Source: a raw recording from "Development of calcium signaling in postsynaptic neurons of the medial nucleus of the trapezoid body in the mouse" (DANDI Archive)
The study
The medial nucleus of the trapezoid body (MNTB) is an auditory brainstem relay of glycinergic neurons, each driven by a giant glutamatergic synapse, the calyx of Held. The authors image calcium in slices from mice aged one day to three weeks, spanning hearing onset at about day 12, while giving receptor agonists or trains of electrical stimuli.

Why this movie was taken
It is one recording of many, collected to compare calcium signalling through different transmitter receptors across ages. Here AMPA, an agonist of AMPA-type glutamate receptors, is applied to a slice from a female mouse at postnatal day 14. Left: widefield GCaMP fluorescence (brighter when calcium rises), not bleaching-corrected. Right: dF/F against each pixel's first 40 s, smoothed and roughly bleaching-corrected; dark grey is no change, black -6.2%, white +18.5%. It runs 0 to 594.8 s in 100 frames, about 6 s apart (every second raw frame, pixels binned 4x4). Time and dose of application are not stored; the scale is not recorded. Motion is uncorrected: paired light and dark edges suggest movement, slowly darkening cells may be bleaching, and bands or uniform shifts may be optical. The view may be rotated or mirrored.

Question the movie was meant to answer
Does fluorescence in MNTB cells change during a recording with AMPA at this age, and if so when, where and by how much?

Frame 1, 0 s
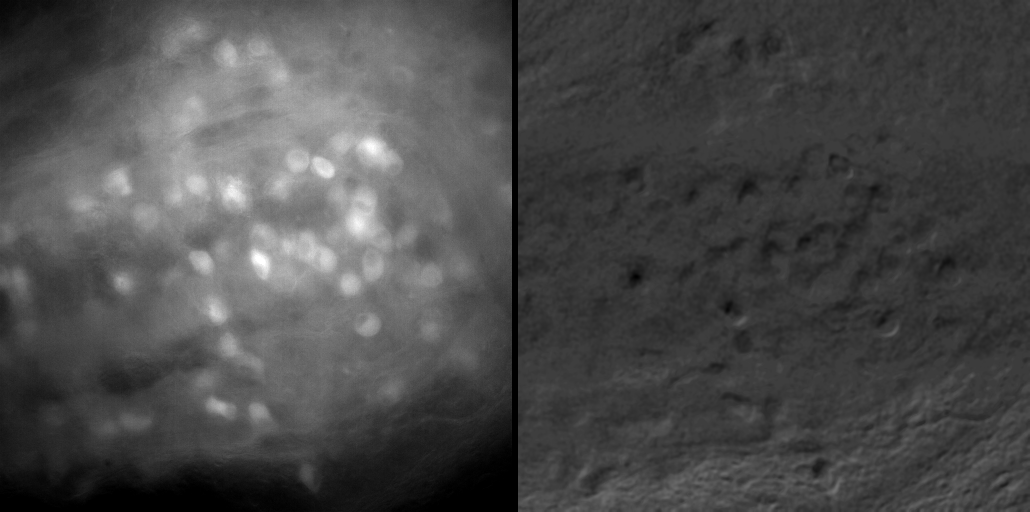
The filmed cells are principal neurons of the MNTB, round and compact glycinergic cells that turn precisely timed input from the opposite ear into inhibition for other auditory brainstem nuclei. Each is normally driven by one calyx of Held, whose glutamate opens AMPA receptors and triggers an action potential almost one for one. Applied AMPA bypasses the calyx and acts directly on the receptors. In other work, calcium then enters through voltage-gated channels opened by depolarisation and, where receptors lack GluA2, through the receptors themselves, while buffers, pumps and exchangers clear it. At P14, about two days after hearing onset, the question is how large and lasting a rise these neurons still allow.

The neurons are now in their baseline state. Several dozen somata stand out by GCaMP above a haze that probably combines labelled neuropil and out-of-focus cells. Their differing brightness may reflect expression and depth as much as resting calcium. Relative fluorescence is near zero across the nucleus, with no coordinated rise. A few somata sit slightly below their own 40 s average, but the adjoining light and dark edges on some point to tissue shift. Those dips therefore cannot be read as low calcium, and nothing yet shows a drug response.

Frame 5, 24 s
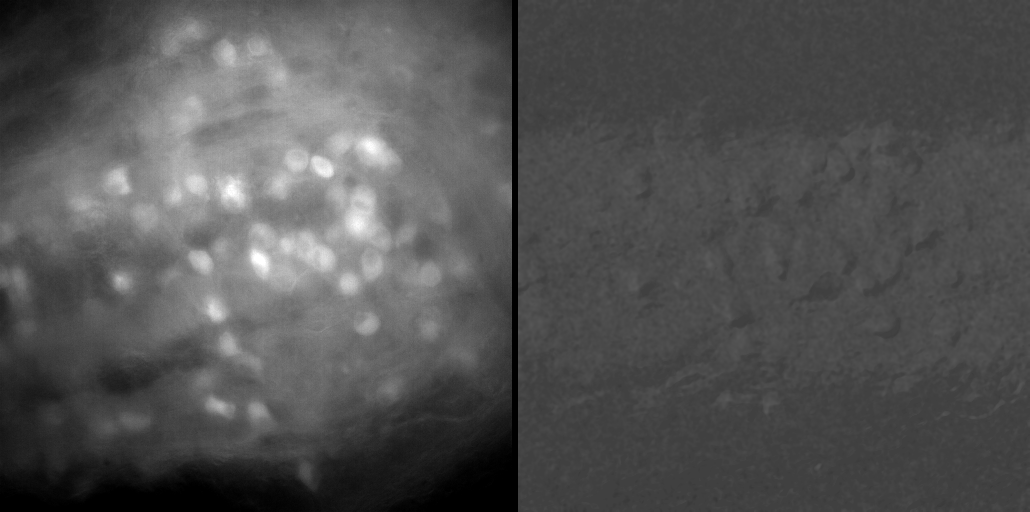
The MNTB neurons remain at rest, with no calcium rise in any soma or across the nucleus that stands out from the flicker. This quiet fits principal neurons in a slice, whose calyces have lost their drive from the ear. In other work, low-threshold potassium channels at this age also hold these cells near rest and limit them to brief firing, so little calcium probably enters through voltage-gated channels. Brief single spikes could still be missed at about 6 s per frame.

The dark patches and paired edges on the somata persist to 12 s, then largely vanish together by 18 s. So abrupt a change, shared by cells and the cell-poor margin, points to the slice shifting rather than to many neurons recovering from low calcium, which supports the earlier caution. The brightening at 6 s spans horizontal bands regardless of anatomy and reverses by 12 s, so it is probably optical. These frames also lie within the 40 s reference, which itself pulls values toward zero.

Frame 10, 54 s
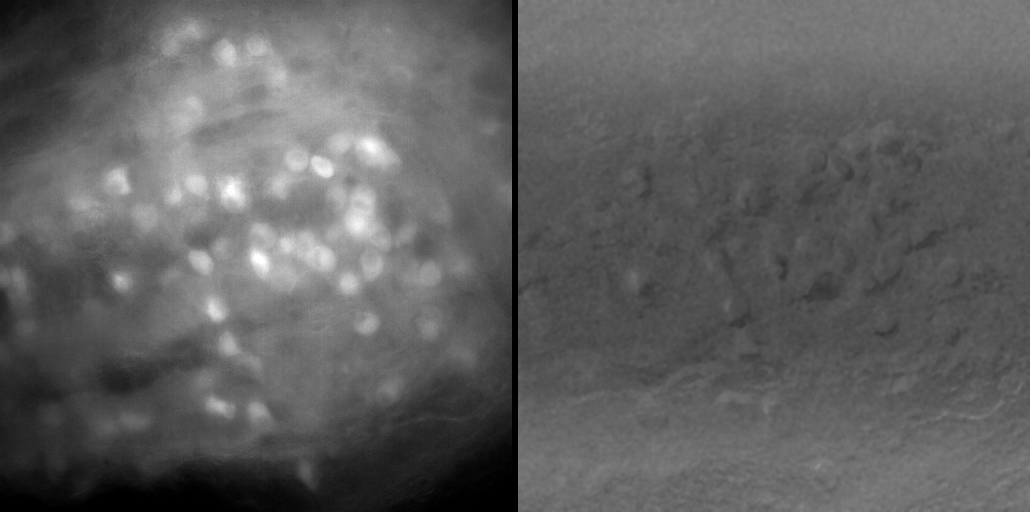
The principal neurons still show no calcium response through 54 s. The somata keep their raw GCaMP brightness, and none brightens across its whole cell body, as would be expected if AMPA had depolarised it enough to drive calcium entry. Whether the drug has reached the slice is unknown. In other work, calyx synapses around this age rely on fast GluA4-rich AMPA receptors that desensitise quickly, so slowly arriving agonist could carry only a small steady current, leaving calcium below what GCaMP detects.

What does change is not cellular. From 48 s fluorescence climbs along two straight bands above and below the cell-rich middle, crossing tissue and the nearly empty margins alike, so the source is probably optical rather than neuropil calcium. Meanwhile dark crescents, some with light partners, deepen gradually on the same somata and on fibre-like strands. That fits the slice drifting slowly from its reference position, rather than individual neurons losing calcium.

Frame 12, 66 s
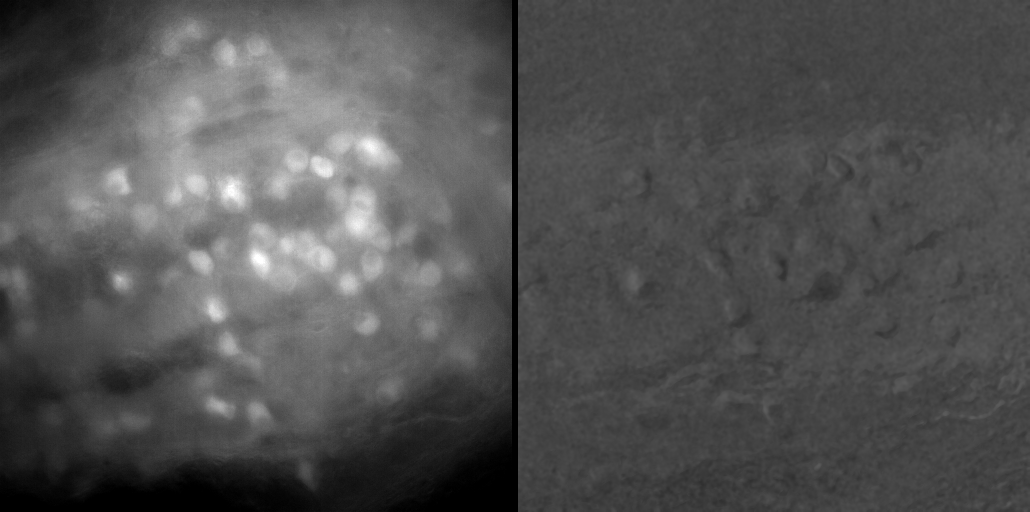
The principal neurons remain at rest through 66 s: no soma brightens as a whole in GCaMP, and no group of neighbouring cells rises together. If AMPA has reached the slice, it has not yet depolarised these cells enough to produce a detectable, sustained calcium load, but the application time is unknown, so this may simply be continued baseline.

The bands flanking the cell-rich middle persist at 60 s and are gone by 66 s, leaving tissue and nearly empty margins alike close to zero. Such a joint loss supports the earlier optical reading over calcium clearance from neuropil. The bands reached roughly 5%, so a real response of that size would need to follow cell outlines to be believed.

The crescents on somata and strands outlast the bands, which points to a separate cause. Their paired light and dark sides still fit a small displacement of the slice, not calcium loss in particular neurons.

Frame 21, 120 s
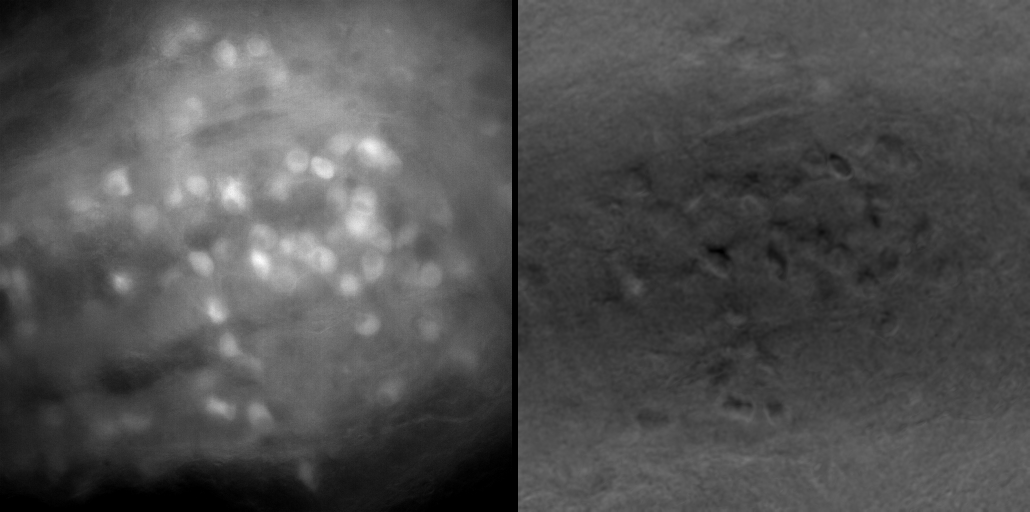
The principal neurons still give no AMPA-like calcium rise by 120 s. Their somata look unchanged in raw GCaMP, and no cell bodies brighten together, so any depolarisation present has not produced a detectable sustained calcium load.

The nucleus instead dims modestly. From about 96 s relative fluorescence sinks across the cell-rich middle, reaching perhaps 1–2% below baseline by 120 s, with individual patches down about 5%. Falling calcium is an unlikely reading, because resting calcium is already low and AMPA should raise it. Between 84 and 96 s the pattern on several somata also changes. A neighbouring pair in the lower nucleus goes from light edges to dark centres with light rims, and another gains a dark upper edge with a light lower one. Such rims suggest a change of focus besides sideways drift, with imperfectly corrected bleaching perhaps adding to it. Drug-induced tissue swelling could also shift focus, but nothing here demonstrates it. The flanking bands return at 72 s and then fluctuate, so they remain probably optical.

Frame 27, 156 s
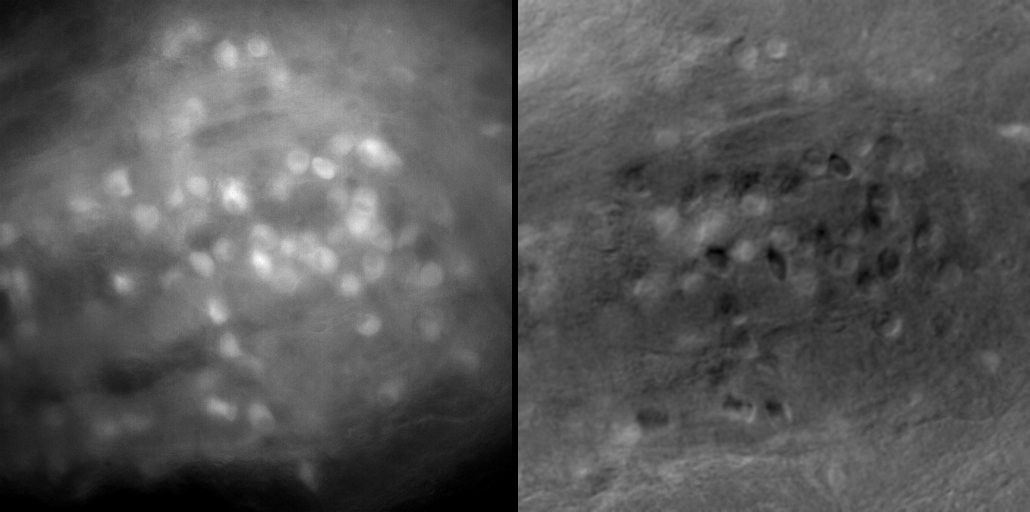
A subset of MNTB cells, probably principal neurons, now begins the first convincing calcium rise. Between 150 and 156 s several somata in the middle-left of the nucleus gain about 4-5% across their cell bodies, to roughly 4-6% above baseline in their brighter parts, and some are also brighter in raw GCaMP. A pair near the upper edge had started at 150 s and gains a further 1-2%. The older crescents barely change, so slice movement alone is a poor explanation. AMPA arriving is the likely cause, with depolarisation opening voltage-gated calcium channels, though recruited synaptic input could contribute.

Before this, the nucleus kept dimming slightly until about 144 s. At 150 s the upper tissue toward the near lateral edge brightens and stays bright, and at 156 s haze along the near lateral edge climbs about 3% together with the first somata. This order could mark the side from which drug enters, or responding neuropil and out-of-focus cells, although the earlier optical bands keep the most diffuse part uncertain.

Many somata, including several of the brightest, remain dark. They may receive drug later, respond weakly, or have rises masked by drift and high resting fluorescence.

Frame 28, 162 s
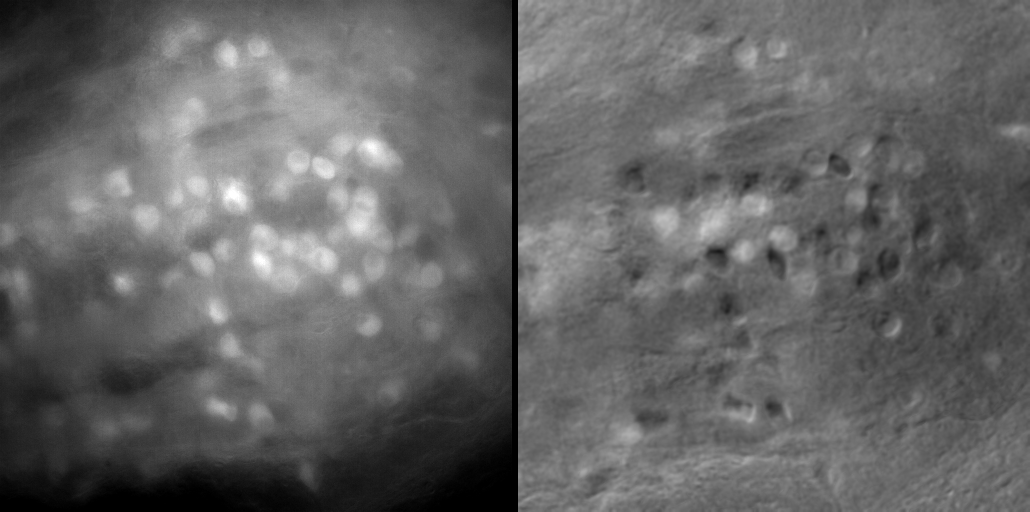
The calcium response becomes tissue-wide in this single step, and the responding MNTB neurons lead it. The five or so somata clustered in the middle-left of the nucleus climb to about 8-12% above baseline across their cell bodies, both upper cells strengthen, and somata farther across the nucleus start to rise, in raw GCaMP too. A rise that builds over successive 6 s frames suggests sustained depolarisation, with calcium entry, probably largely through voltage-gated channels, outpacing buffering and extrusion.

Tissue between the cells rises with them: haze at the near lateral edge jumps from about 3% to 8%, the cell-rich middle gains about 3% on average, and the far side only about 1%. This gradient from the near lateral side fits drug spreading across the slice and neuropil or out-of-focus neurons responding with the focused cells. The upper tissue also brightens further instead of fading, which weakens a purely optical reading of it.

A few of the brightest somata directly beside responders gain only about 3%, less than the haze around them. They may differ in receptor current, excitability, calcium buffering or GCaMP level, and drift and focus may still hide small rises.

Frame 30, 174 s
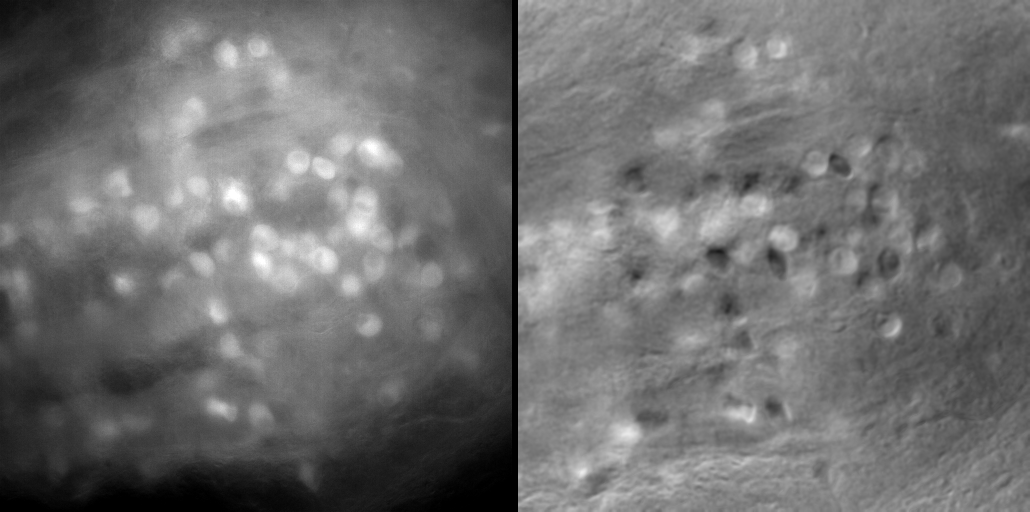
The AMPA-like response is spreading to more MNTB cells while the first responders reach a plateau. The early middle-left somata add up to about 3% more by 168-174 s and then level off near 11-13% above baseline; only one small soma among them eases, by 1-2%. Calcium entry there is probably now balanced by extrusion and buffering, perhaps as AMPA receptors desensitise or calcium channels inactivate.

Somata toward the far side of the nucleus are still climbing, from about 2-3% at 162 s to 4-8% by 174 s, and those nearest the early group are ahead of those farther out. Two structures near the lower margin strengthen as well, one of them already raised since about 150-156 s. Staggered onsets in this order favour drug access from the near side, with depth and excitability adding local differences.

Haze toward the near lateral edge keeps growing to about 11%, and tissue across the nucleus rises too, so neuropil or out-of-focus neurons probably share the response. Several bright somata stay dark beside responders because they gain less than this haze, while rims and crescents show that displacement still distorts their signals.

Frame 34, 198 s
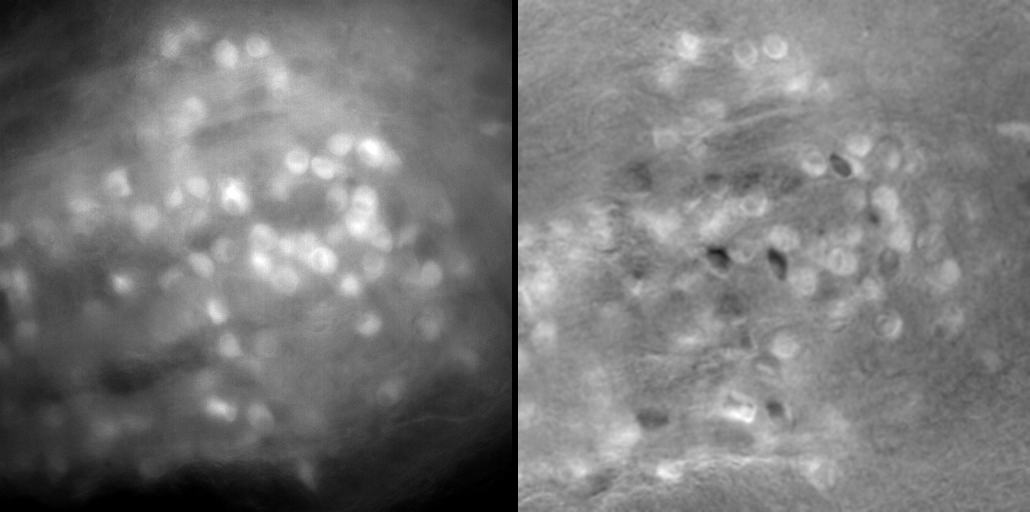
The calcium response now extends strongly to MNTB neurons on the far side of the nucleus, while the first responders hold their plateau. After little change between 174 and 180 s, a stacked group of far-side somata, a lone cell beyond them and cells near the upper edge brighten across their bodies through 198 s, gaining roughly 3-5%. Over the same period the early middle-left somata stay within about 1-2% of their 174 s level. This sequence fits AMPA reaching or recruiting neurons at different times, with depolarisation sustained enough in the earlier cells for calcium entry to keep matching extrusion.

Part of the 186 s step is movement, because the whole slice shifts by a small fraction of a cell width, the tissue's embossed texture flattens and several crescents soften at once. The continued whole-soma rise afterwards is better evidence for calcium. The new responders reach roughly 7-12%, but the surrounding haze has itself risen by 5-9%, probably from neuropil and out-of-focus neurons, so the rise specific to each soma is only a few per cent.

A few dark bodies persist beside responders; displacement, focus or bleaching may explain them, and they do not demonstrate calcium loss.

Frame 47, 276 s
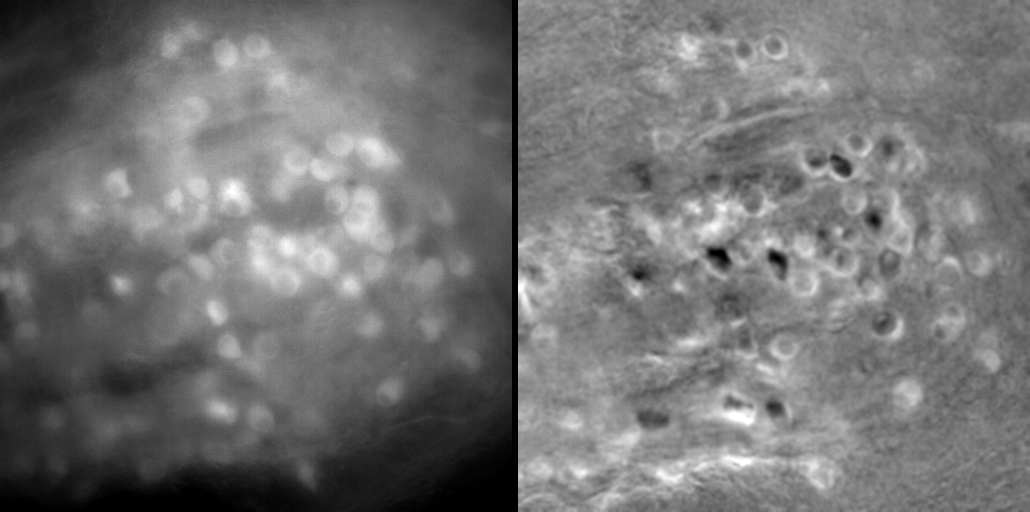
The calcium response peaks across the MNTB and reaches cells at the far edge of the nucleus before a general decline begins. Fluorescence in the cell-rich middle, somata and haze together, tops out between about 216 and 234 s and has fallen by roughly 1.5% by 276 s. A soma near the far lower border rises from about 192 s and is highest near 234 s; a neighbour closer to the lower margin climbs until about 246 s and stays high to 276 s, roughly 10% or more above baseline. Both are also brighter in raw GCaMP. Since the middle-left had reached half its rise by about 157 s and the far border only by about 205 s, the order suggests AMPA spreading across the nucleus over some 50 s, with local differences in sensitivity.

In the far-side cluster and upper pair, cell centres fade mainly after 222 s, leaving light rims. Calcium extrusion and buffering now probably outpace entry, but several centres fall toward or below baseline, so focus change, bleaching or swelling from ion and water entry probably contributes. Surrounding haze also recedes. The middle-left cells remain clearly raised, so recovery is uneven.

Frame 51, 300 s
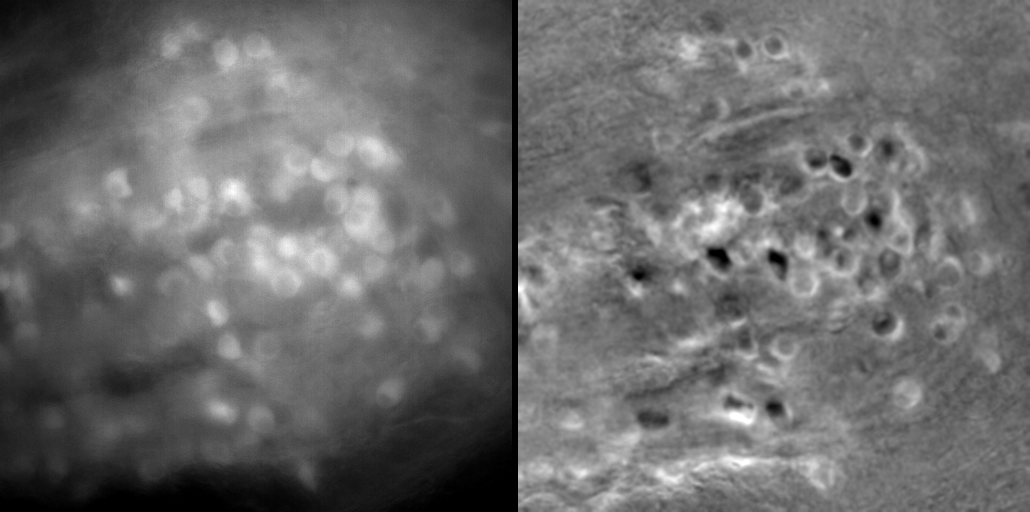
The MNTB neurons are now mainly recovering, with no convincing new whole-soma response by 300 s. The late-responding soma near the far lower border and its neighbour closer to the lower margin both fade gradually, the former leaving a faint rim around a dimmer centre. Centres in the upper pair and far-side cluster also sink a little further. Extrusion and buffering probably still outpace calcium entry, although the surrounding tissue darkens slightly too, so part of this decline may be bleaching or optical.

The middle-left of the nucleus differs: a patch among the early responders stays raised and becomes brighter and more continuous from about 288 s. Its irregular outline suggests neuropil or out-of-focus cells as well as somata, so prolonged or renewed calcium entry is possible, but local swelling or focus change could contribute. The darkest bodies hardly change, which fits persistent displacement better than an ongoing calcium signal.

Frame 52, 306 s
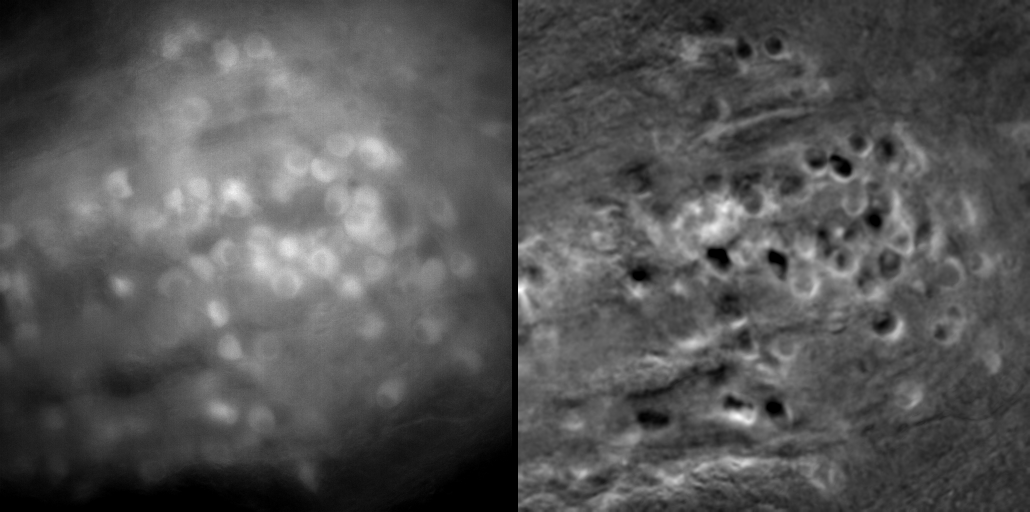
The MNTB neurons show no new calcium event in this 6 s step. Relative fluorescence drops everywhere at once, by about 5-6% in the tissue above and below the cell-rich middle, nearly empty margins included, but by only about 2% in the middle itself. Calcium clearance would be expected to differ between cells and to spare tissue with little GCaMP, and the flanking pattern matches the earlier optical bands. The slice also jumps slightly in the same step, with sharper fibre-like texture and with the late-responding neuron near the lower margin now keeping its remaining signal on one side. An optical change together with movement is therefore the likelier cause.

The middle-left patch still stands about 5% above its surroundings, as before, so local calcium entry or swelling there may persist through the shared drop. Somata that look darker have mostly fallen with their neighbourhood, giving no evidence of faster extrusion. The band offset inflated signals most in the upper cells and those near the lower margin, so their apparent rises were larger than their calcium response. In the middle of the nucleus, where the bands have little effect, most of the earlier rise was not part of this artefact.

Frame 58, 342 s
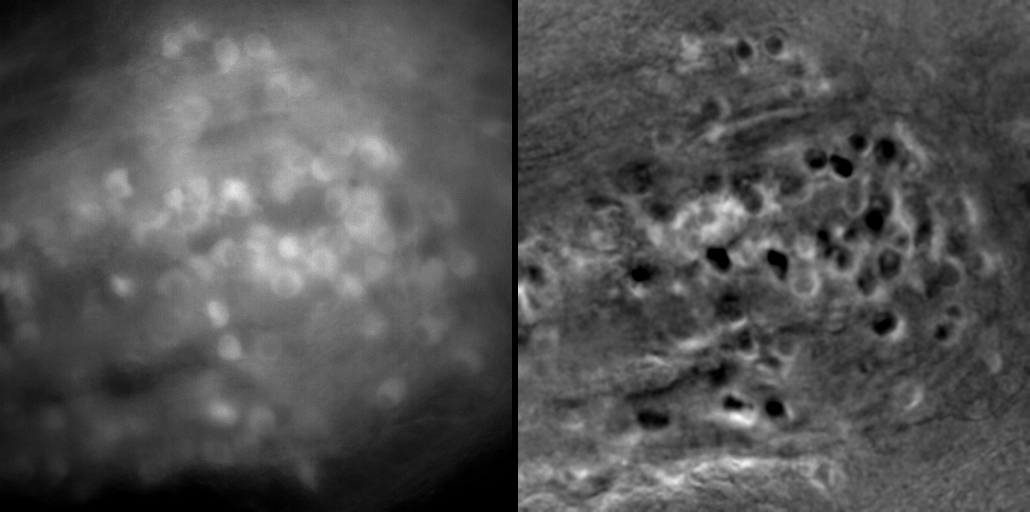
The MNTB neurons continue to recover, with no new whole-soma calcium rise. Far-side cells decline gradually through 342 s: centres in the stacked group darken further, a rimmed soma at that edge loses much of its interior signal, and the late responder near the lower margin keeps only a weak, one-sided highlight. The cell-rich middle as a whole also sinks by about 2%, whereas the flanking tissue regains roughly half of its 306 s drop by 312 s. Far-side somata fall 3-4%, so only part of their loss is cell-specific, and a further small slice shift at 324 s reshapes their edges.

Calcium extrusion and buffering can explain the return toward baseline, but probably not centres several per cent below it, because resting calcium leaves little room to fall. Swelling could dilute GCaMP and push cell edges outward, matching dark centres with light rims; acidification after a calcium load could also dim GCaMP. Bleaching or focus drift remain possible.

The middle-left patch dims only in step with its surroundings and stays about 5% above them, so any calcium entry or swelling there persists but has stopped growing.

